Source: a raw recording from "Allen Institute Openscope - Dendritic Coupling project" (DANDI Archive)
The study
Awake, head-fixed mice, free to run on a wheel, view Gabor-patch sequences and natural movies whose patterns are violated in later sessions. Two cortical depths are imaged at once to ask whether coupling between apical dendrites and cell bodies depends on how well visual input matches predictions.

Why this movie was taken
It is one recording of many, not chosen for what it shows, and may be uneventful. Male mouse 661749 (Cux2-CreERT2;Camk2a-tTA;Ai93, 100 days old), anteromedial visual area. Layer 2/3 pyramidal neurons express GCaMP6f (brighter when calcium rises with activity). Left panel: nominal depth 70 µm, aimed at apical dendrites (may include upper somata). Right: 165 µm, aimed at cell bodies. A bright cell can ghost at the same spot in the other panel. Blank screen 0 to 9.9 s; then regular Gabor sequences to 50.1 s (four 0.3 s images plus 0.3 s blank, every 1.5 s), no violations. Running speed 0 cm/s throughout. Two-photon, 9.5 Hz, 3 raw frames averaged per movie frame (about 0.32 s), so individual images are barely resolved. Motion-corrected and denoised by the authors; fixed contrast set separately per panel, gamma 0.7. Scale not recorded; view may be rotated or mirrored.

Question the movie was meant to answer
Does fluorescence at each depth change over time, where, and with any relation to the visual stimulus or between the two planes?

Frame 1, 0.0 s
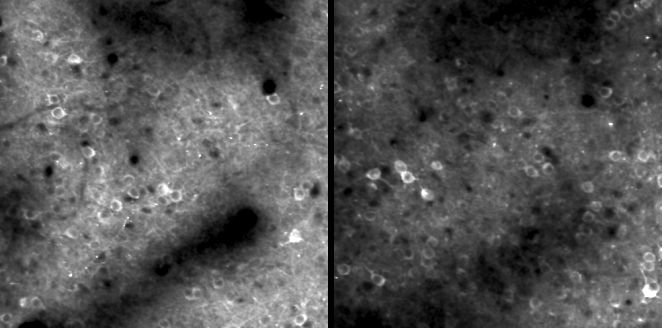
Layer 2/3 pyramidal neurons in a higher visual area are imaged at two depths, so that input to apical dendrites near the surface can be compared with output from deeper cell bodies. Feedforward visual drive is known to reach mainly basal and perisomatic dendrites, while much feedback arrives on apical tufts in layer 1. Spikes and dendritic events admit calcium, which GCaMP6f reports within tens to hundreds of milliseconds and which decays over several hundred more. The experiment asks whether predictable input alters this coupling; here the Gabor sequences will contain no violations.

At 70 µm, dense neuropil of unresolved dendrites and axons carries much of the signal, with bright puncta that are probably processes in cross-section. Ring-shaped somata show that this plane already enters upper layer 2. At 165 µm, somata stand out more clearly, some with proximal dendrites; their dark centres are nuclei that exclude the sensor. Blood vessels lack GCaMP and appear as dark spots and a broad band, the latter probably a surface vessel's shadow.

The mouse is still and the screen blank. A few somata are very bright, including one near-filled cell in each plane, but one frame cannot separate calcium activity from high expression, so this is only a baseline.

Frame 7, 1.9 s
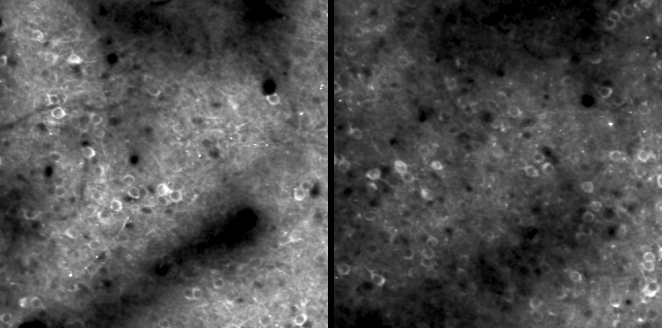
A few layer 2/3 neurons are finishing calcium transients that began before or just as the recording started, while the screen is still blank. In the deeper plane, one soma in a small cluster dims to a faint ring by 0.3 s, just as its neighbour peaks and then fades over about a second. The near-filled cell far from this cluster stays brilliant through 0.3 s and then declines, leaving a ring around a dark nucleus. The near-filled upper-plane cell fades into the neuropil by about 0.9 s. This answers the baseline question: much of their brightness was activity, not high expression. The decline probably reflects calcium extrusion and GCaMP6f unbinding after spike bursts.

A compact structure near the deep plane's edge also rises at 0.3 s, peaks at 0.6 s and fades by 1.3 s; an upper-plane patch at the same edge brightens briefly with it, a first and unproven hint of activity shared across depth. Late in the interval another deep soma brightens modestly, while most cells hold steady. This looks like sparse spontaneous firing, without visual drive or running. The bright upper and deep somata occupy different positions, so neither is the other's ghost, and no dendrite can yet be assigned to a soma.

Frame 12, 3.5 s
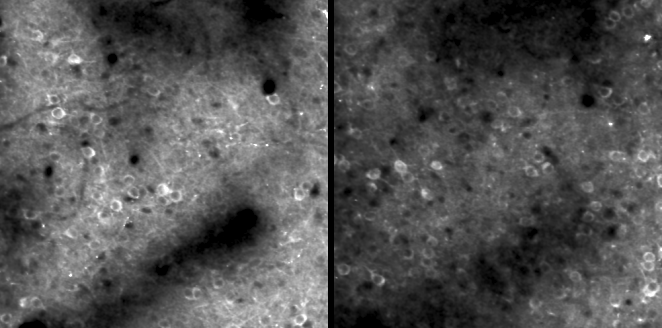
A compact structure near the edge of the deeper plane undergoes its second and stronger calcium rise, while most layer 2/3 somata hold steady. It is only a faint speck at 1.9 s, brightens by 2.5 s, and climbs to the brightest object in that plane by 3.2 to 3.5 s. It is smaller than its ring-shaped neighbours, so it is probably a thick dendrite or the tip of a soma. The build-up over more than a second suggests repeated spikes rather than one.

Upper-plane processes brighten with it. The patch at the same field edge rises from about 2.8 s, as it did in the first transient, and so does a row of fine beads farther from the edge; scattered puncta beyond the vessel shadow follow. The row looks like axonal boutons or a thin varicose dendrite. A weak spot directly above the deep structure may be its ghost, but the patch, beads and puncta lie elsewhere and cannot be. Two shared transients make coincidence less likely; branches of one neuron or shared input both fit, and no continuous link is visible.

Elsewhere, one deep punctum flashes at 2.5 s and fades by 2.8 s. With the screen still blank and the mouse still, all this is spontaneous.

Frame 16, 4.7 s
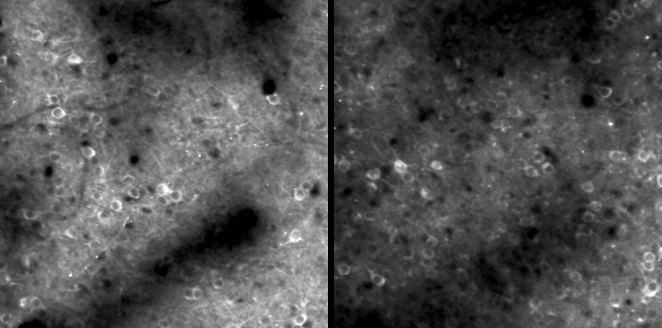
A layer 2/3 neuron in the upper plane, just beyond the blunt end of the vessel shadow, begins its second spontaneous calcium transient; it is the cell that was near-filled at 0.0 s. Its soma barely stands out from the neuropil through 4.4 s, then appears as a bright ring by 4.7 s, and its attached process brightens too. Such a rapid onset fits a short burst of spikes opening voltage-gated calcium channels, although this time resolution cannot show whether soma or dendrite led. No matching brightening appears at that spot in the deeper plane.

Meanwhile the compact deep structure stays bright through 3.8 s, drops sharply by 4.1 s and is a small speck by 4.7 s, probably as firing stops and calcium is cleared. The upper-plane edge patch and scattered puncta on that side also fade. This shared decline modestly strengthens the case for one neuron or a common input, but proves neither. One deep soma in the small cluster also brightens slightly by 4.7 s. The neuropil changes little, so activity remains sparse on the blank screen.

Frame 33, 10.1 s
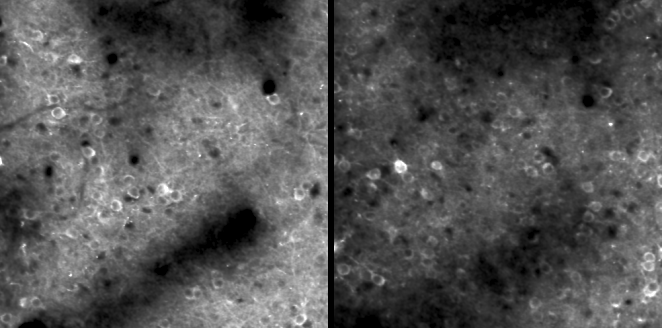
Deep layer 2/3 neurons fire in separate, repeated bouts while the screen is still blank, and one soma now shows a likely partner in the dendritic plane. This soma with radiating dendrites fills at 5.0 s, again at 7.3 to 7.6 s and again at 10.1 s. Each time a small upper-plane punctum beside its position brightens in the same frames, while the deep plane at the punctum's own spot stays dark, so it is not a ghost. It is probably the cell's apical dendrite passing through that depth, lit by backpropagating spikes.

A compact structure nearby, a small soma or thick dendrite, brightens at 5.4 to 5.7 s and more strongly from 6.9 to 8.2 s, close to the soma's first two bouts but not in step, and is silent at 10.1 s. The two may share some input. In the cluster at the opposite edge, one soma peaks at 6.6 s and its neighbour at 8.2 to 8.5 s. The compact edge structure fires a third time around 8.2 s; the upper bead row follows, but the upper edge patch barely responds, which weakens the case for that patch.

Gabor images began at 9.9 s. By 10.1 s processes near the edges of both planes are bright and the neuropil is a few percent higher, no more than its swings on the blank screen, so one frame cannot separate evoked from spontaneous firing.

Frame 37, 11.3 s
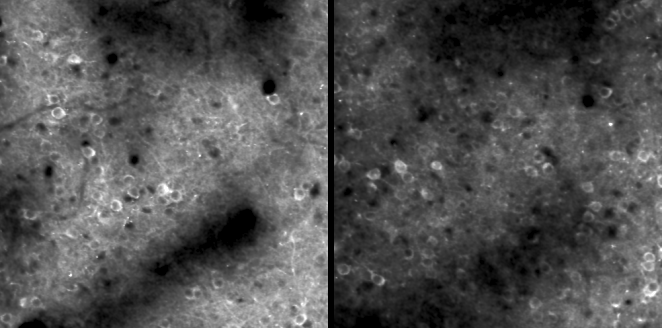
The first complete run of Gabor images evokes no strong population response: most layer 2/3 somata hold steady in both planes through the four images and into the blank. The neuropil rises by about 5% in both planes by 10.4 s and is back by 11.3 s, which could be a weak evoked response, but swings as large occurred on the blank screen. In the upper plane a few processes, including one at the edge of the vessel shadow, peak at 10.1 to 10.4 s and then fade. Neurons here may be tuned to other orientations or positions, or evoked responses may be too small or brief to see in averaged frames.

The clearest change is a decline. The deep soma that refilled at 10.1 s dims steadily, most steeply by 10.7 s, and is a moderately bright cell with a dark nucleus by 11.3 s; its upper-plane punctum dims with it. It is probably clearing calcium after its burst. Since it fades while images continue, the first sequence did not sustain its firing.

The edge processes also fade, those in the upper plane by about 11.0 s and the deep one mostly by 11.3 s, so any onset response was brief. A thin branching upper-plane dendrite beyond the blunt end of the vessel shadow grows slightly brighter by 11.3 s. One sequence cannot show whether any of this is evoked.

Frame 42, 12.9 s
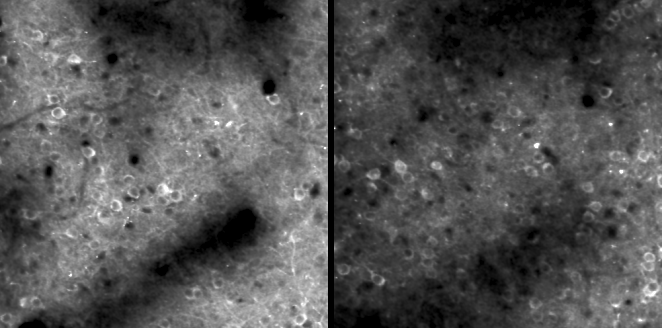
An upper-plane layer 2/3 soma fires strongly for the first time as the second Gabor sequence begins. It was silent through the whole blank screen and the first sequence, brightens by 11.7 s, about 0.3 s after sequence onset, peaks near 12.3 s, then fades toward a ring. That timing suits a visually driven neuron, but one response cannot show it.

Several small processes become active late in the same sequence. In the deeper plane, a punctum beside a slit-like vessel is faint at 12.0 s, brightens through 12.3 and 12.6 s and is still growing at 12.9 s. Two adjacent puncta and another nearer the edge jump at 12.6 s, and the edge one is already dimming by 12.9 s. They are probably thick dendrites in cross-section carrying spike-driven or local dendritic calcium, though some could be tips of somata.

In the upper plane, two neighbouring puncta also appear at 12.6 s and strengthen, much as the vessel-side punctum does, and an edge process rises with the deep adjacent puncta. All lie at different positions from their deep counterparts, so a ghost is unlikely, but shared neurons are unproven. Most other somata hold steady.

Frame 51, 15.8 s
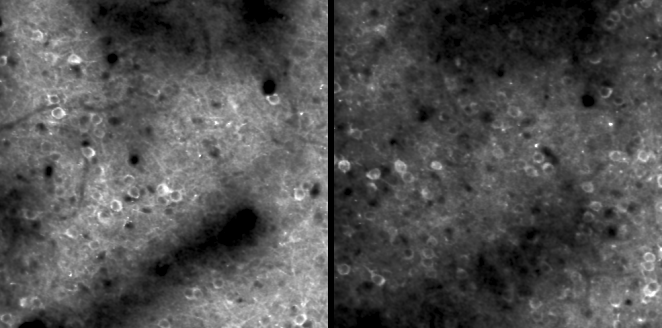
The deep punctum beside the slit-like vessel and the upper-plane pair share a second calcium transient. The upper pair fades by 13.9 s while the deep punctum falls only partly; all are bright again by 14.5 s, stay high through about 15.4 s and dim from 15.8 s. Two matched cycles at separate positions strengthen the case for branches of one neuron, or for shared input, although no connection is visible. Both rises came near the end of a Gabor sequence, but none followed the first sequence, and all are fading as the fourth ends, so strict stimulus locking looks unlikely.

The adjacent deep puncta near the edge flare at 14.5 s, as do a second patch below them and, more weakly, a soma beside the round vessel. The puncta and the second patch are already rising by 14.2 s, around the blank before the fourth sequence, so its first image is probably not the trigger. An upper-plane process offset from these puncta flares with them, as it did at 12.6 s, another possible cross-depth partner.

Other deep somata fire singly: one at 13.9 s, another at 15.1 s, and an edge cell at 15.4 s. Around 12.6 to 14.8 s more cells and processes are active than on the blank screen, yet they remain a small minority.

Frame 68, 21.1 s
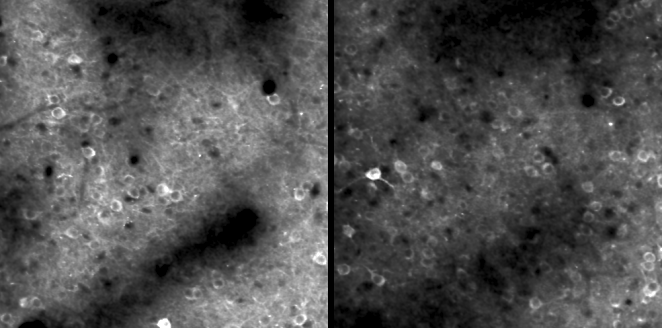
At least three layer 2/3 neurons reach strong calcium peaks together near 21.1 s, during the eighth Gabor sequence. A deep soma with radiating dendrites, a neighbour of the one that filled at 7.6 and 10.1 s and quiet until now, goes from a modest ring to brilliant between 20.8 and 21.1 s. Its proximal dendrites brighten too, probably because spikes backpropagate into them. A faint patch at the same spot in the upper plane is probably its ghost, but a thin upper-plane branch to one side also lights up where the deep plane shows nothing, so it may be a dendrite of this cell. In the upper plane, a soma at the field border peaks as well; it had already fired from 19.2 s and dipped at 20.5 s. Another at a neighbouring border rises from 20.8 s. Visual drive could contribute, but the staggered starts also fit shared spontaneous input or chance.

Earlier, the upper soma that answered the second sequence fires again at 16.1 s, just after the fifth began, and stays nearly dark in the sequences between. Single deep cells fire in turn: one at 16.7 s, two at 18.3 s, two at 19.9 s and one at 20.5 s. The coupled deep punctum and upper pair fade together and do not fire again by 21.1 s. Activity is otherwise sparse.

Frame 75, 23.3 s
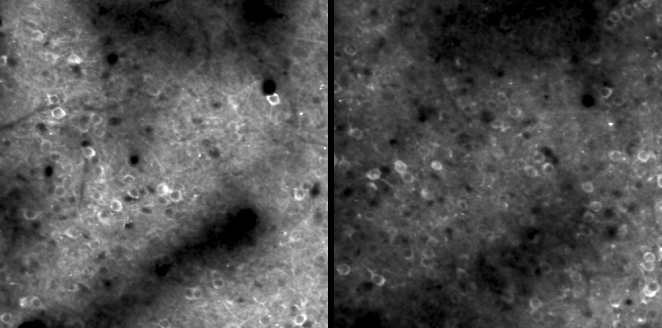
An upper-plane soma answers the start of a Gabor sequence for a third time: it jumps by 22.1 s, just after the ninth sequence begins, peaks at 22.4 s and has mostly faded by 23.0 s. It did the same after the second and fifth onsets and was silent on the blank screen, so visual drive is now the better explanation for this cell. Three small deep somata and one member of a touching deep pair, the latter weakly, brighten at 22.1 to 22.4 s and fade within about a second. Their timing also fits onset-evoked firing, but they did not respond to earlier onsets, so chance remains possible for them.

The three neurons that peaked together now separate: both upper-plane border somata are already fading at 21.4 s, while the deep soma with radiating dendrites peaks then and shrinks to a modest ring by 22.1 s. Its proximal dendrites dim with it, and the thin upper-plane branch is dark by 21.8 s, as expected if spiking has stopped and calcium is being cleared. The differing peaks weaken the case for one tightly shared drive.

Two other deep cells flare around 22.7 to 23.0 s, and the upper soma beside the round vessel brightens at 23.3 s. These staggered transients look like individual firing. The neuropil changes little to the eye.

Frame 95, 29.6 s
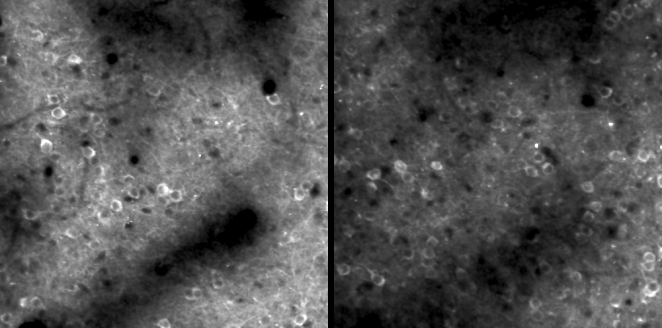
The upper-plane soma that follows sequence onsets keeps doing so, but only in some sequences. It is barely visible at 24.3 s, rises at 24.9 s, peaks at 25.2 s, is faint from 26.5 to 29.3 s and refills at 29.6 s; a short process at its top lights up too, probably by spike backpropagation. Both bouts begin as the eleventh and fourteenth sequences start, while the two between leave it dim. Selective answering is what a tuned neuron could do: in a related study with the same design, the mean patch orientation changed at random among four from one sequence to the next [PMC10192216]. The orientations shown here are not recorded.

The deep punctum beside the slit-like vessel and the upper-plane pair fire again after more than ten quiet seconds, at 27.1 to 27.4 s, when one upper member is clearly the stronger, and at 29.6 s, with the deep punctum dimmer between. This recurring match strengthens the case for one neuron's branches or shared input, still without a visible connection.

Elsewhere, a deep edge soma peaks at 24.3 s and an upper border soma fires at 25.5 to 26.2 s and again from 28.1 s. A small deep soma that fired at 22.1 s refires at 27.7 s, and nearby upper-plane puncta brighten with it both times. The upper soma beside the round vessel has faded by 24.0 s.

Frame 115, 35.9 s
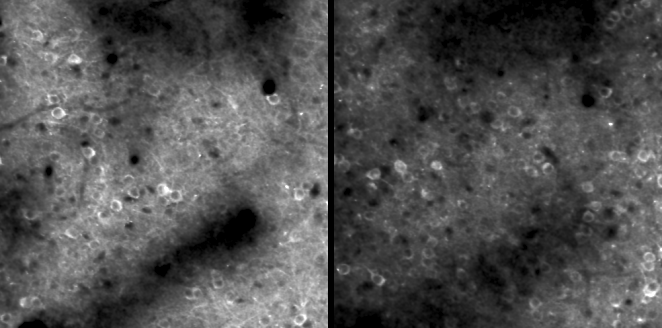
The onset-following upper-plane soma fires in two successive sequences before falling silent. After its 29.6 s bout it is a faint ring by 31.8 s, brightens more weakly at 32.8 s in the sixteenth sequence, dips by 33.7 s, then fires strongly again from 34.0 s, peaking at 34.4 s in the seventeenth, and is faint by 35.3 s. It stays dim as the eighteenth sequence runs. Every one of its bouts so far has begun within about the first half second of a sequence and none came on the blank screen, which makes chance timing unlikely; it is a visually driven cell that answers only some sequences.

Most other layer 2/3 activity winds down to a sparser state. An upper-plane soma beyond the vessel shadow's blunt end peaks at 31.2 s, other small upper-plane structures and one deep cell flash at 29.9 to 30.9 s, and the upper border soma fires more weakly around 33.1 s. The deep punctum beside the slit-like vessel and the upper-plane pair fade together, weak by 30.6 s and lost by 31.2 s. Their matched decline again fits branches of one neuron or shared input. Few other cells brighten, so the response to the Gabors is confined to a minority.

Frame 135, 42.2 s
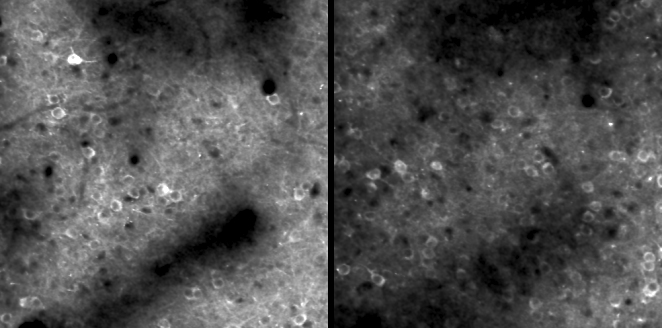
Two upper-plane layer 2/3 neurons fire strong, separate bursts while most somata hold steady. One neuron, a steady bright ring through 38.1 s, begins to fill at 38.5 s, peaks at 39.1 s with a short process at its side, and is nearly a ring again by 40.0 s. The fall within a second fits a brief spike burst followed by calcium clearance. A second neuron near the small round vessel stays modest until 41.3 s, rises at 41.6 s and peaks at 41.9 s, still filled at 42.2 s as its two thin dendrites brighten. Backpropagating spikes probably carry calcium into them, though dendrite-led activity cannot be excluded.

Both bursts begin just after a sequence starts, the twentieth and twenty-second, so visual drive is possible, but each cell bursts only once in this interval. The onset-following upper soma stays silent throughout, so its drive is selective or has weakened.

The deep soma that fired on the blank screen brightens weakly at 40.3 to 40.7 s, and the same small upper-plane punctum brightens with it, a fourth match that supports an apical dendrite of that cell. Smaller transients are staggered: upper processes at 36.3 to 37.2 s, a deep soma by the slit-like vessel at 36.6 to 36.9 s, a deep punctum at 39.7 s, and two deep somata at 41.0 s.

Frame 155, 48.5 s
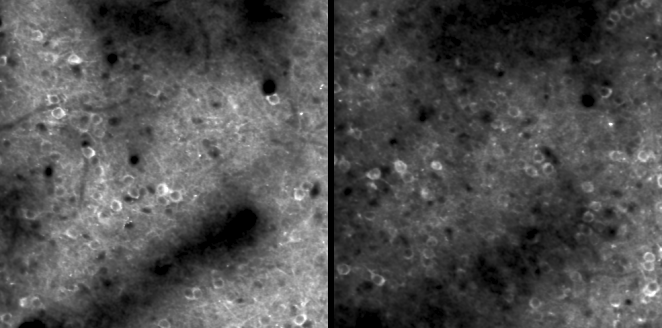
The onset-following upper-plane soma resumes after about ten silent seconds: it rises at 44.4 s and peaks at 44.8 s as the twenty-fourth sequence begins, then rises at 47.6 s and peaks at 47.9 s in the twenty-sixth. Both bouts again come just after sequence onset, so its visual drive had paused rather than vanished.

The deep punctum beside the slit-like vessel and the upper-plane pair fire together again after a longer pause: all are inconspicuous at 45.1 s, rising by 45.7 s, peak at 46.0 s and are faint by 47.6 s. The rise starts before the twenty-fifth sequence, near the blank that ends the twenty-fourth, and most sequences pass without one, so this group is not reliably driven. The recurrence makes chance overlap very unlikely and fits branches of one neuron or shared input, though no link is visible.

The upper neuron with two thin dendrites holds its calcium high through 44.1 s, suggesting continued spiking, then declines, its dendrites dimming with it. In the deep corner cluster, one soma fills by 45.1 s, dips and peaks again at 46.0 s, when a nearby cell joins it; both are down by 47.6 s. Two small deep somata flare briefly at 45.4 s, and an upper soma beyond the vessel shadow's blunt end at 47.0 to 47.6 s. Activity remains sparse and staggered.

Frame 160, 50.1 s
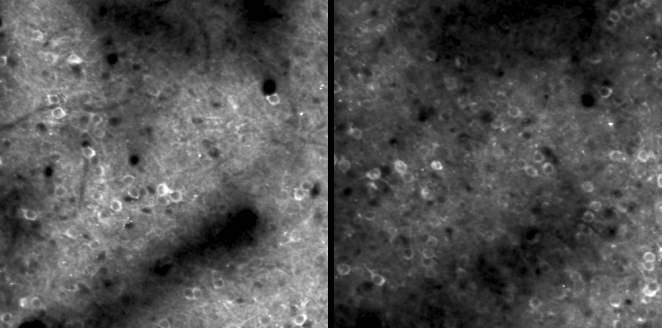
Layer 2/3 stays sparse and mostly quiet through the last Gabor sequence, with only isolated cells firing. In the deeper plane, one soma in the loose row of bright cells is steady through 49.5 s, then brightens at 49.8 s and is already declining at 50.1 s, as expected for a short spike burst. In the upper plane, a soma beside the dark patch at the field edge brightens modestly at 50.1 s, and a few puncta flash at 49.5 to 49.8 s, probably brief calcium events in dendrites. None has a clear partner in the other plane. The onset-following upper soma does not answer this sequence.

The two somata rise late in the sequence, but nothing shows that they are driven by it. Most somata hold steady. Across the recording, most neurons fire in staggered bouts, as they did on the blank screen, so there is no strong population response to the predictable images. One upper soma is the exception, firing nine times, always early in a sequence and never on the blank screen. Two cross-depth matches recur: the deep punctum with the upper pair, and a deep soma with one upper punctum. The second is the better candidate for a soma and its apical dendrite, still without a traced connection.

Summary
Layer 2/3 pyramidal neurons combine feedforward input with feedback arriving on apical dendrites. Spikes and dendritic events admit calcium, which GCaMP6f reports. Here activity was mostly sparse and staggered. Early brightness in a few somata faded by 1.9 s, showing that it was largely calcium activity rather than high expression. On the blank screen, single cells fired spontaneously, including a deep soma that filled at 5.0 and 7.6 s and again at 10.1 s, just after Gabor onset. During the Gabors one upper soma, silent on the blank screen, fired nine times (peaks at 12.3, 16.1, 22.4, 25.2, 29.6, 32.8, 34.4, 44.8 and 47.9 s), always beginning early in a sequence. Most other cells fired individually: three peaked together near 21.1 s, and others burst at 39.1 and 41.9 s. Several transients included nearby dendrites, probably through backpropagating spikes. Neuropil varied by only a few percent, and many somata kept stable rings to 50.1 s.

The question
The movie answers it partly. Fluorescence clearly changes over time at both depths, mainly in scattered somata and small processes: compare the filled deep soma at 10.1 s with its ring at 15.8 s. Most cells show no relation to the stimulus, and similar transients occurred on the blank screen. The onset-following upper soma is a clear exception: it answered 9 of 27 sequences, and shuffling its intervals rarely gives such locking (p about 0.0002). Neuropil around it ran about 2.6% higher early in sequences than late, and upper-plane transients began somewhat more often early in sequences; deep-plane transients showed no such bias. Between planes, the deep punctum and upper pair rose together near 12.9, 14.8, 27.4, 29.6 and 46.0 s (correlation 0.92), and the deep soma of 5.0, 7.6, 10.1 and 40.5 s had a matching upper punctum each time (0.87). Both matches lie at offset positions, so ghosts do not explain them, although faint ghosts of bright deep cells do occur. This suggests coupling but does not prove it, because no connection is traced. Without violations or running, the movie cannot test whether coupling depends on prediction.

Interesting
First, the onset-following soma answers about a third of sequences. In a related study with the same design, patch orientation changed at random among four between sequences [PMC10192216], so tuning could explain this; fluctuating excitability could too, since it skipped about ten seconds. I am confident of the locking, not its cause. Sorting its responses by the logged orientation of each sequence would test it.

Second, the deep soma and its upper punctum fire together on blank screen and Gabors alike, as a soma and its apical dendrite should. Confidence is moderate. Correlating traces across the full session, then tracing the process in a z-stack, would test this. The deep punctum and upper pair could be branches of one neuron or separate neurons sharing input, and the same tests apply.

Third, some somata stay bright rings for 50 s while others appear only when firing. This may reflect unequal sensor expression, focal depth or steady firing. I am confident of the difference, not its cause. A co-expressed calcium-insensitive marker, or targeted electrical recording, could separate these explanations.

